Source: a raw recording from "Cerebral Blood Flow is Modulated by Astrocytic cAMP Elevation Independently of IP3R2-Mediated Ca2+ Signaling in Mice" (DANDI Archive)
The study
Astrocytes wrap the brain's blood vessels. The authors ask whether a rise in astrocyte cAMP changes vessel diameter, and whether that needs calcium release through the IP3 receptor type 2. bPAC, a bacterial enzyme that makes cAMP under blue light, was expressed in mouse cortical astrocytes by AAV. Controls, IP3R2 knockouts, startle and whisker stimulation serve as comparisons.

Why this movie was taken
It is one of many recordings of astrocyte calcium around a light pulse, in bPAC and control mice; it was not chosen for what it shows. A female C57BL/6j bPAC mouse, 10 weeks, under ketamine-xylazine, has somatosensory cortex filmed from above with a one-photon macroscope. Left: fluorescence of a red astrocyte calcium indicator, brighter when calcium rises; vessels are dark, single cells unresolved. Right: smoothed change from the first 14 s (mid-grey none, white brighter, black dimmer; ±40.8%). Blue light is on from 14.2 to 15.2 s; the even flash then is light leaking into the camera. The excerpt runs 0 to 89.4 s, 150 frames about 0.6 s apart, each averaging 3 raw frames. Blood volume, movement and bleaching also alter brightness; motion and bleaching are uncorrected. Scale not recorded; orientation may be rotated or mirrored.

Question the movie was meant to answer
Does the astrocyte calcium signal change after the light pulse, and if so in which direction, when, where and for how long?

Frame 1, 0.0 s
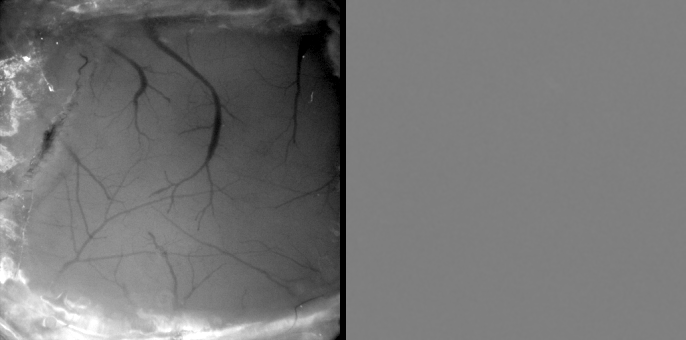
Astrocytes tile this patch of somatosensory cortex, their fine processes contacting synapses and their endfeet sheathing the vessels that dive in from the surface. At rest they keep cytosolic calcium low, pumping it into the endoplasmic reticulum. In other work, noradrenaline and other transmitters acting on Gq receptors make IP3, which opens IP3R2 and releases that store, often across many astrocytes at once under arousal. Gs receptors raise cAMP instead, and how far cAMP alone can move calcium is less settled. Here bPAC lets a light pulse make cAMP inside the astrocytes without any transmitter, so a later change in the indicator would test that link, though blood volume can also alter the brightness.

Now the astrocytes are at baseline, before the light. The indicator gives a diffuse glow across the cortex, the pooled signal of many unresolved cells, and the change map is almost uniformly neutral, so no patch stands out from its early average. Branching pial vessels appear dark, probably because haemoglobin absorbs light and the blood holds no indicator. The uneven glow cannot be read as resting calcium, since expression and illumination also shape it, and the very bright rim is probably bone, cement or tissue at the window edge. Ketamine-xylazine probably damps spontaneous astrocyte activity.

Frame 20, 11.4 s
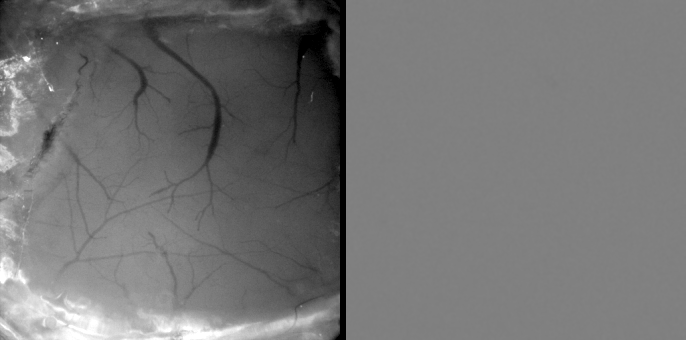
The astrocyte population holds its resting state through these eleven seconds: the cortex flickers by less than 1% around its average, with no patch brightening, no wave spreading and no steady drift. Because the indicator pools many cells, this rules out a large synchronous calcium rise, such as an arousal-driven one, but not small events in single processes or endfeet, which would average away here. The quiet fits the damping expected under ketamine-xylazine, though this recording alone cannot show that anaesthesia is the cause.

The vessels are not entirely still. At its upper bend, a short stretch of the large pial vessel slowly darkens on the map and widens on both sides by nearly a tenth, while the same vessel just beyond the bend keeps its width. Spontaneous vasomotion would do this; a shift of the tissue would move one edge in and the other out. The other measured pial vessels keep their course and width, and bleaching is too slow to see over this span. The map is referenced to this same period, so a constant level of calcium would look neutral whether high or low. What the baseline does give is stability: a sustained departure after the light would stand out clearly.

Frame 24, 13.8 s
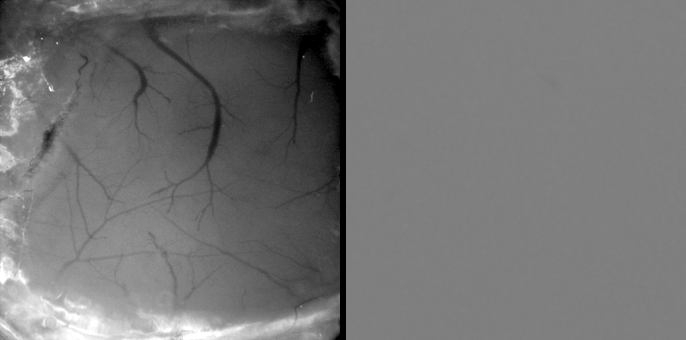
The astrocyte population stays at rest right up to the light: the parenchyma is still neutral at 13.8 s, less than half a second before bPAC is switched on. With no rise or drift already under way, a sustained change after the pulse could not easily be put down to a trend that began beforehand.

The one local departure is vascular. The short stretch at the upper bend of the large pial vessel keeps darkening and is now more than a tenth wider than at the start, with both edges moving outward. Blood absorbs light, so the vessel is probably filling and dilating there, as spontaneous vasomotion could do; a sideways shift would not widen it. A calcium fall in nearby endfeet is less likely, because the dimming follows the vessel and not the surrounding tissue. Because it precedes the light, it cannot be a cAMP effect, and any further widening at this spot would have to be judged against this trend.

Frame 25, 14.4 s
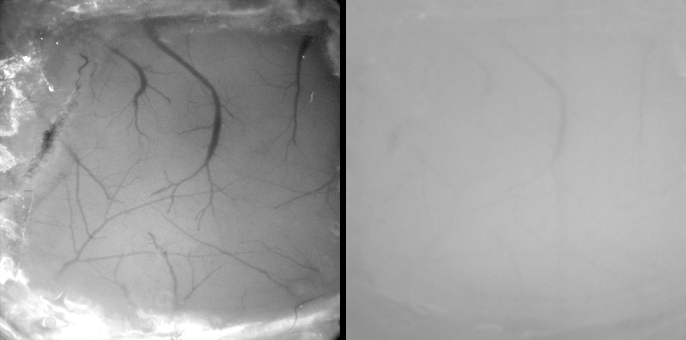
The blue light has now reached the astrocytes, so bPAC is probably starting to turn ATP into cAMP inside them, without any receptor being engaged. In neurons, a 50 ms blue pulse to bPAC drives a cAMP-gated current that peaks in about 1.2 s and takes about 10 s to halve (PMC8522238), so cAMP should outlast the pulse. Nothing in this movie reports cAMP directly.

The calcium response cannot be read yet. The whole field brightens within one frame, by about 16 to 19% in most of the cortex and 10 to 14% at the bone or cement around the window, where few or no astrocytes should contribute. Most of this is stimulus light reaching the camera; an early indicator signal beneath it cannot be excluded, because the cortex gains somewhat more than the rim. The pial vessels gain less brightness than the tissue around them, probably because haemoglobin absorbs blue light strongly. They show no sudden widening, so this contrast is no evidence of dilation. A real astrocyte response would have to show once the light is off, against the stable baseline.

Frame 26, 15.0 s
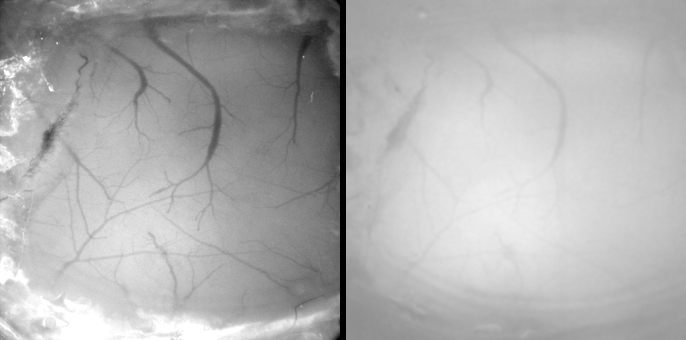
The astrocytes are probably already raising their calcium, within a second of light onset, because the cortex brightens while leaked light should be falling. The pulse ends partway through this average, and in a control mouse given the same pulse the flash drops to about half here, over cortex and rim alike. In this mouse the left and lower central cortex instead climbs from about 16% to 30% above baseline, and the rim holds or gains rather than dimming. A second signal has therefore been added to the leak, strongest over the tissue; some of it probably scatters into the rim.

If it is calcium, the rise is broad, strongest in the central and lower cortex, with no travelling front; cAMP made across many cells at once could do this. However, in other work blue light directly and briefly brightens some red calcium indicators (PMC3586699, PMC4846379), and that too would follow the indicator. The vessels gain less and show no sudden widening, so dilation is not evident. Persistence after 15.2 s, and its time course, will help separate the two.

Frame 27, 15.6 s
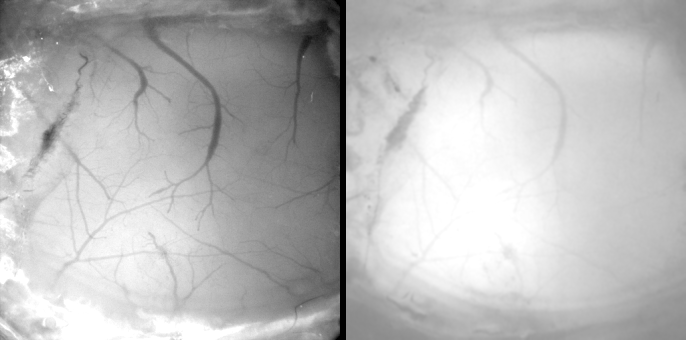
The astrocytes are raising their calcium across much of this cortex, as far as the indicator can report it, because the signal keeps climbing after the blue light ended at 15.2 s. In a control mouse given the same pulse the flash has gone by this frame and nothing remains above baseline, so neither leak nor a lasting effect of blue light on the indicator readily explains the rise. In other work a directly photoactivated red indicator relaxes within about a second (PMC3586699), whereas this signal is still growing. The left and lower central cortex averages about 39% above baseline, with its brightest part at the map's ceiling. The other side stays near 22%, now without the leak that helped lift it, so it too is probably rising, but less, perhaps from weaker bPAC, indicator or light there.

The rise is nearly simultaneous with no travelling front, as expected if many cells make cAMP together; whether IP3R2 supplies the calcium cannot be seen. The rim has not darkened and in places brightens, so it probably receives scattered cortical fluorescence. Pial vessels lag the tissue but show no sudden widening, so they do not produce the change.

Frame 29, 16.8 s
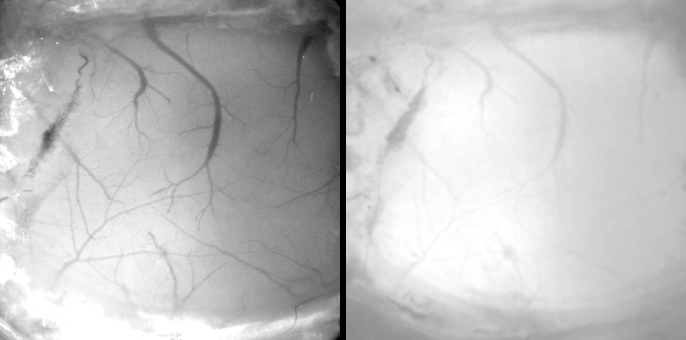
The astrocytes reach their calcium peak near 16.2 s, about a second after the light ends, and nearly everywhere in the cortex in the same frame. The left and lower central cortex averages about 42% above baseline at that moment, and its brightest part about 44%, just beyond the map's ceiling; by 16.8 s it has eased to 39%. The other side peaks at about 25% and slips to 24%, and no front crosses between them. The further rise without light again argues against direct photoactivation of the indicator.

The astrocytes are probably now clearing calcium by pumping it into the endoplasmic reticulum and out of the cell, faster than it is released. cAMP probably remains high, so calcium may not simply track it. One lower frame cannot establish a decay, and the cortex is still far above baseline.

The fine vessels reappear on the map because the tissue around them has left the ceiling, and they do not widen visibly. The rim has itself risen further since the pulse and peaks with or just after the cortex, so scattered cortical fluorescence, not leftover stimulus light, explains it.

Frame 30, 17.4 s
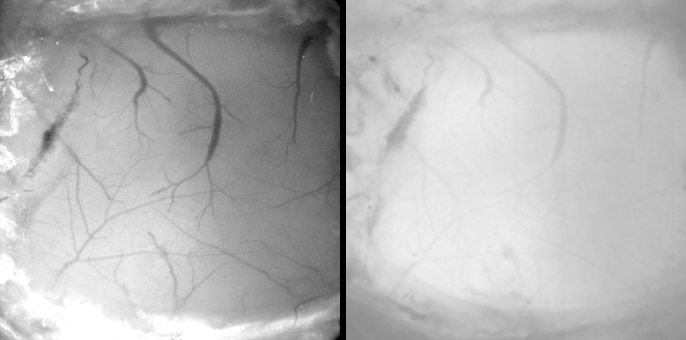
The astrocytes are now in a clear decline from their calcium peak: a second consecutive lower frame confirms the decay I could only suggest at 16.8 s. The left and lower central cortex, which was at or near the map's ceiling, is now all below it, at roughly a third above baseline. The other side falls too, to about 21%, so the side-to-side difference persists and no front retreats across the tissue. That pattern fits each astrocyte clearing its own calcium as release wanes, probably through SERCA and plasma-membrane pumps, although the indicator's unbinding rate also limits how fast the signal can drop.

In neurons a bPAC-driven cAMP signal takes about 10 s to halve (PMC8522238). If astrocytes are similar, cAMP outlasts this decline, and calcium release may be transient even while cAMP stays high. More blood absorbing light remains a possible contributor. No general widening of the pial vessels supports it, but capillary volume cannot be seen. The signal remains far above baseline, so whether it will settle there or undershoot is still open.

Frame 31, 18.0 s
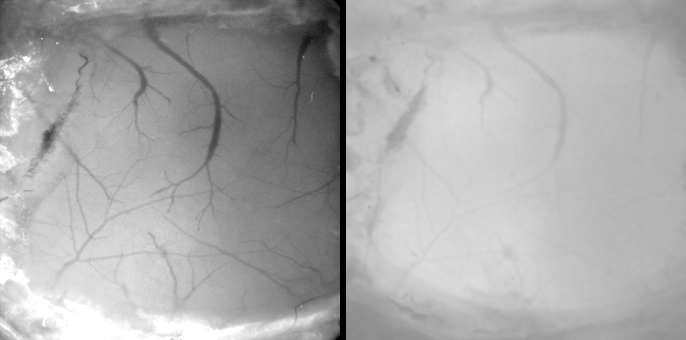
The astrocytes keep lowering their calcium, and the fall is now steep: the left and lower central cortex drops from roughly a third above baseline to about 27% in 0.6 s. The other side falls by fewer points, from 21 to 17%, but by a similar proportion. That is what would be expected if astrocytes across the field clear calcium with similar kinetics from different peaks, probably as release wanes and SERCA and plasma-membrane pumps catch up. No front retreats across the tissue, so cells seem to recover in parallel rather than in sequence.

At this pace most of the rise would be gone within several seconds, although a slower tail could follow, particularly if cAMP stays high. Indicator unbinding may also shape the decay. Pial vessels show no general widening, so visible dilation does not explain the dimming, but capillary blood volume remains unresolved. All of the cortex is still clearly above baseline.

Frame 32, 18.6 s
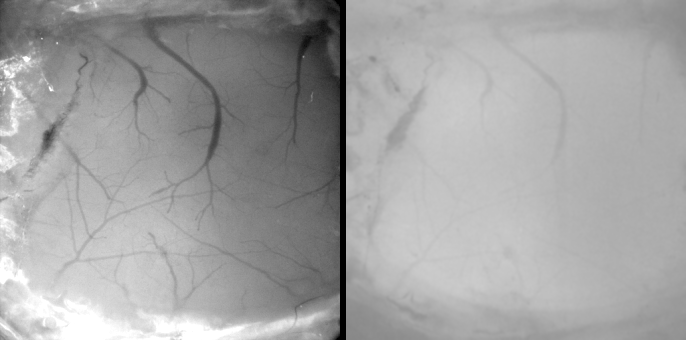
The astrocytes continue to clear calcium in parallel: the left and lower central cortex falls from about a quarter above baseline to just over a fifth in 0.6 s, and the other side also declines from its lower level. The drop is similar to or slightly smaller than the one before, so the decay may be starting to slow as it would if pumping weakens with falling calcium. Two intervals cannot establish that curve. No patch re-brightens and no front appears, so there is no sign yet of a second wave of release, even though cAMP is probably still raised.

The fine pial vessels stand out less on the map as the tissue around them falls. Their earlier contrast was therefore probably just a smaller gain in fluorescence over blood. Dilation should instead have deepened or broadened the dark lines, so large vessel widening still does not explain the decline, though capillary volume remains unseen.

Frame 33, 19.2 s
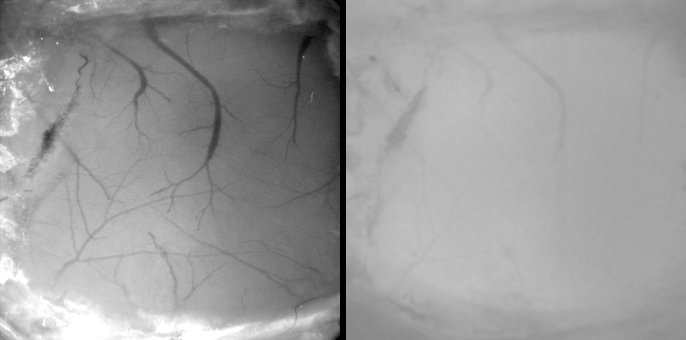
The astrocytes go on clearing calcium, but the absolute pace is now easing: the left and lower central cortex falls from 22% to a little under a fifth above baseline, about 3.5 points, where the previous two steps lost about 6 and 5. In proportion each step still removes about a sixth to a fifth of what remains, so this is close to an exponential decline with a time constant near 3.4 s, as expected if pumping scales with calcium. The signal there passed half its peak at about 18.8 s, some 2.6 s after the peak.

The other side falls by fewer points but in about the same proportion, as parallel clearance from different peaks would predict. Falling release with continued pumping by SERCA and plasma-membrane pumps remains the likeliest cause, with indicator unbinding as a possible contributor.

Fine vessels fade further into the tissue on the map, while the large central pial vessel remains visible as a darker line. Its straight stretch keeps its width, so dilation does not explain the decline, and no second calcium rise has begun.

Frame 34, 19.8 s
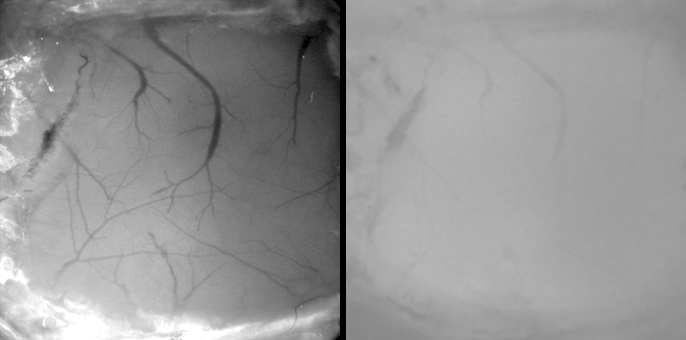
The astrocytes are still clearing calcium: the left and lower central cortex falls from a little under a fifth to roughly 15% above baseline. The other side drops from 12 to 10%, keeping to about three fifths of the stronger side. The decline remains smooth, with no receding front or second release. Pumping by SERCA and the plasma membrane probably still outpaces release, even if cAMP stays high, with indicator unbinding possibly setting part of the pace.

A small round patch in the lower central cortex has risen less than its surroundings in both frames, so it is not a new event. It lies where a pial vessel meets a thin vessel crossing it and the blood is already darkest at rest, perhaps a point where a vessel dives; local blood absorption explains it better than a distinct calcium response in a few astrocytes. The resolved pial vessels show no general widening. Calcium has not yet returned to baseline, so a slow tail or undershoot remains possible.

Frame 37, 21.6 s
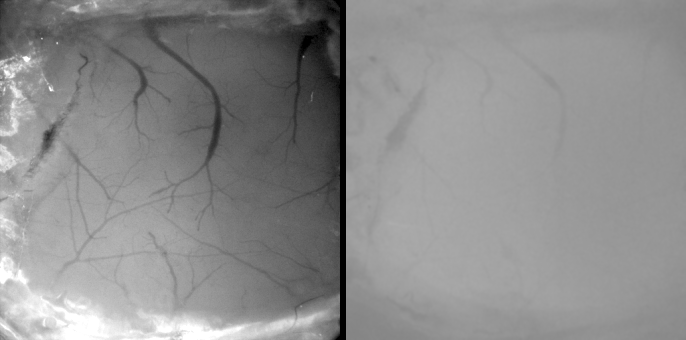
The astrocytes are still clearing calcium, but more slowly. The left and lower central cortex falls from roughly 15% to about 12% above baseline over 1.8 s, whereas it was losing around 3 points every 0.6 s just before. The loss is now smaller in proportion as well, so the fast exponential phase is giving way to a tail. SERCA and plasma-membrane pumps would be expected to move less calcium as its concentration falls, and a little continued release, perhaps sustained by lingering cAMP, could add to it; the movie cannot separate these. The other side is at 7%, still about three fifths of the stronger side, so the two shrink together.

A vascular event begins here. Near the ragged vessel, a fine vessel that was a faint dark line at rest turns slightly brighter than its surroundings on the map, from about 20.4 s and by about 1% at 21.6 s. It is probably losing the blood that darkened it, by narrowing or emptying. No neighbouring vessel does this, and one vessel changing after the light does not show that astrocytes drove it. The small round patch is fading into its surroundings as they dim. No second calcium rise appears.

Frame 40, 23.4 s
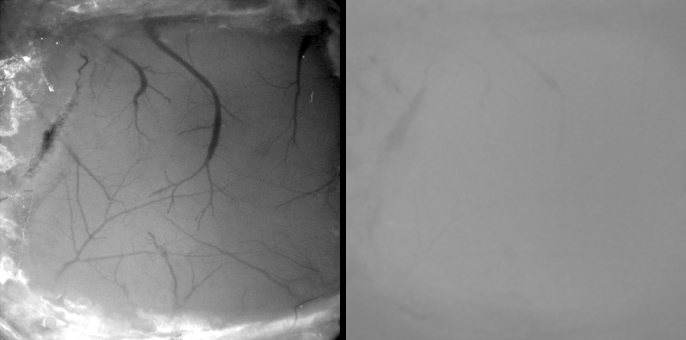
The astrocytes are still clearing calcium, with the left and lower central cortex easing from about 12% to about 8% above baseline in 1.8 s. That is close to the pace of the previous interval, so the slow tail continues. The other side falls to about 5% and no second release appears. The small round patch has all but merged with its surroundings.

The vessels now behave differently from one another. The large central pial vessel keeps fading on the map, as a smaller signal gain over blood predicts. The fine vessel near the ragged one remains brighter than its surroundings by a little over 1% and can no longer be followed in the fluorescence, so it is probably still short of blood. A thin pial vessel crossing the lower cortex and its side branch, by contrast, emerge as dark lines from 22.8 s and persist at 23.4 s. Fading tissue contrast cannot explain this, so these vessels may be holding more blood, although no widening is resolved there. Opposite changes in nearby vessels look more like local vasomotion than one common response, and whether astrocyte cAMP or calcium drives either cannot be told here.

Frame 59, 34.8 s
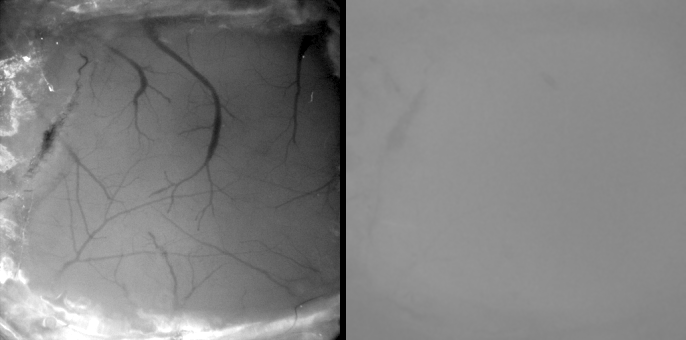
The astrocytes have entered a long, shallow tail. The left and lower central cortex eases only from about 8% to about 6% above baseline over these 11 s, a fraction of its earlier pace. The other side is near 3%, and no second large release or undershoot appears. Two small swells, of one to two points near 27 and 32 s, cross the cortex together. They are larger than the flicker before the light, but small synchronous calcium changes cannot be told from blood volume there. Nearly 20 s after the light, calcium is probably still a little above rest, with release and clearance almost balanced; lingering cAMP could sustain some release. Bleaching would lower the signal, and a control mouse at this time is slightly below its baseline, so neither bleaching nor the pulse alone explains an elevation.

The thin pial vessel that darkened at 23.4 s is fainter at 25.2 s and nearly gone by 27.0 s, so passing vasomotion is likelier than a sustained response. The bend of the large vessel was widest near 23 to 26 s, roughly a sixth or more wider than at the start, and is now slowly narrowing; as most of that widening preceded the light, it is not clearly a cAMP effect. The fine vessel near the ragged one stays pale.

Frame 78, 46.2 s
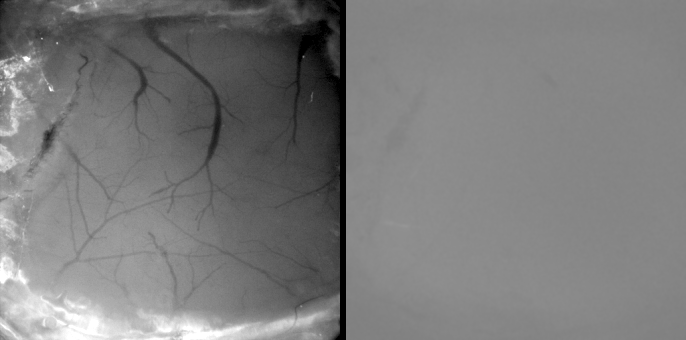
The astrocytes are still in the shallow tail. The left and lower central cortex eases from about 6% to about 4% above baseline over 11 s, with the other side near 2%, and small fluctuations between frames are a sizeable part of this trend. Some 31 s after the light there is no second large release, no travelling front and no undershoot. Calcium has therefore probably settled close to, but not fully at, rest, with pumps nearly matching any release that lingering cAMP still supports. Relaxing photoactivated indicator is a poor explanation: a control mouse given the same pulse shows no elevation and has dimmed by about 2% by now. Bleaching may therefore be hiding part of the elevation here.

The ragged dark vessel beside the window edge stays dimmer than the surrounding tissue on the map throughout, and this contrast weakens slightly by 46.2 s. It is near neutral rather than clearly below baseline, so it probably reflects a smaller fluorescence gain over blood, not dilation. The bend of the large vessel goes on narrowing, the fine vessel near the ragged one stays pale, and no other measured pial vessel changes width.

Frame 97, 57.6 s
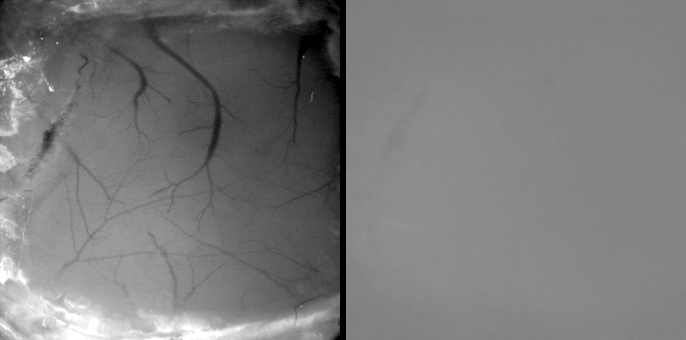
The astrocyte population barely changes over these 11 s: the left and lower central cortex stays about 3 or 4% above baseline, with the other side slightly closer to neutral. Any further decline is no larger than the fluctuation between frames. Some 42 s after the light, calcium is probably close to rest, with pumping and release nearly balanced. No second release, travelling front or undershoot appears, so if cAMP is still raised, it is not driving another large, synchronous calcium rise. The small residue is probably calcium, since the pulse alone leaves none in a control mouse, but uncorrected bleaching, about 3% there by this time, makes its exact size uncertain.

The ragged vessel beside the window edge remains fainter than the tissue around it, and its contrast goes on weakening as the tissue signal falls, as expected if blood simply gained less fluorescence. The streak at the large vessel's bend fades further as that stretch narrows towards its starting width. The fine vessel near the ragged one stays pale, and no other measured pial vessel widens or narrows.

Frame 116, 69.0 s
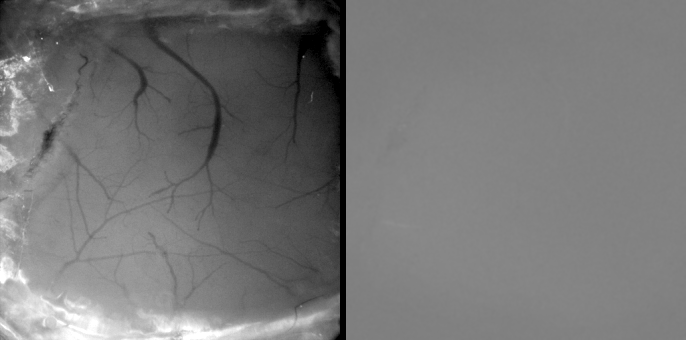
The astrocyte population is almost back to its resting signal and does little else over these 11 s. The left and lower central cortex sits about 2% above baseline at the end and the other side is close to neutral. One small swell near 61 s, about a point high, passes across the whole cortex together and is gone within a few seconds. Nearly 54 s after the light there is no second large release. A control mouse has lost about 4% by this time without any response, so if bleaching is similar here the recovery looks more complete than it is, and a calcium residue of a few percent could be hidden.

Near the ragged vessel, the fine vessel that turned pale some 5 s after the light has still not refilled: it stays slightly brighter than its surroundings on the map, in place and without spreading. It was a dark line before the light, so lost blood explains it better than a lasting calcium rise in astrocyte endfeet. The large vessel's bend is close to its starting width, and no other measured pial vessel changes.

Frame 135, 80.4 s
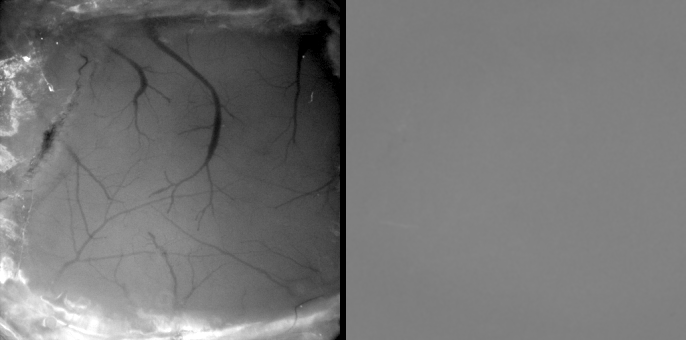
The astrocyte population is now at its pre-light signal. The left and lower central cortex is no more than about 1% above baseline, the other side is neutral and the upper cortex is about 1% below. Some 65 s after the light there is still no second release, travelling front or clear undershoot. The main response was therefore one transient lasting several seconds, followed by a tail of tens of seconds. Any cAMP still raised is not sustaining a large, population-wide calcium elevation. A control mouse has dimmed by more than 5% by now, however, so reaching the old level need not mean that calcium is fully at rest, and this movie does not show when cAMP itself falls.

The ragged vessel's dim patch continues its slow fading and has largely gone by 76.8 s, while a small brighter trace beside it, faint from about the middle sixties, grows. Slow tissue drift, or blood fading less than the bleaching tissue, is likelier than a late astrocyte response. The fine vessel stays pale without spreading, and the large vessel's bend is almost back to its starting width.

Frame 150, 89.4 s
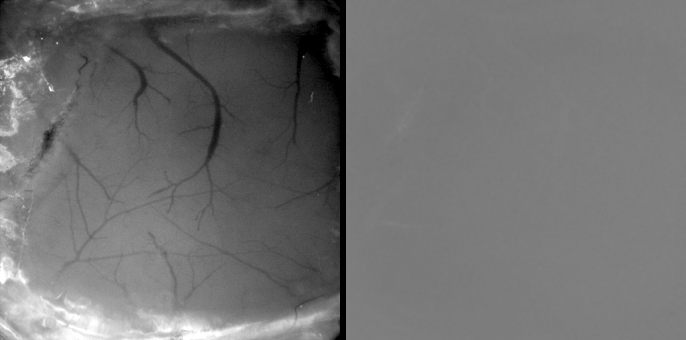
The astrocyte population ends the recording slightly under its pre-light signal: the left, central and upper cortex is about 1 to 2% below baseline, the other side almost neutral. This is more than the frame-to-frame flicker, but a control mouse that never responded ends 5 to 6% below, so bleaching explains it and it is not a convincing calcium undershoot.

The light was followed by one broad increase, peaking about a second after the pulse, halved about 2.6 s later, and then fading over about a minute without a second large release. cAMP-driven calcium release fits this. The same pulse leaves no rise in the control mouse, so indicator photoactivation is an unlikely cause, but one control does not prove dependence on cAMP, and IP3R2 cannot be identified as the source.

The bright trace beside the ragged vessel persists and lengthens along it from about 83 s, and other pial vessels now also look faintly brighter than tissue on the map. Tissue that holds the indicator bleaches while blood does not, so this is likelier than a local calcium rise; slow drift may add to it. The fine pale vessel has not refilled, and the large vessel's bend is close to its starting width.

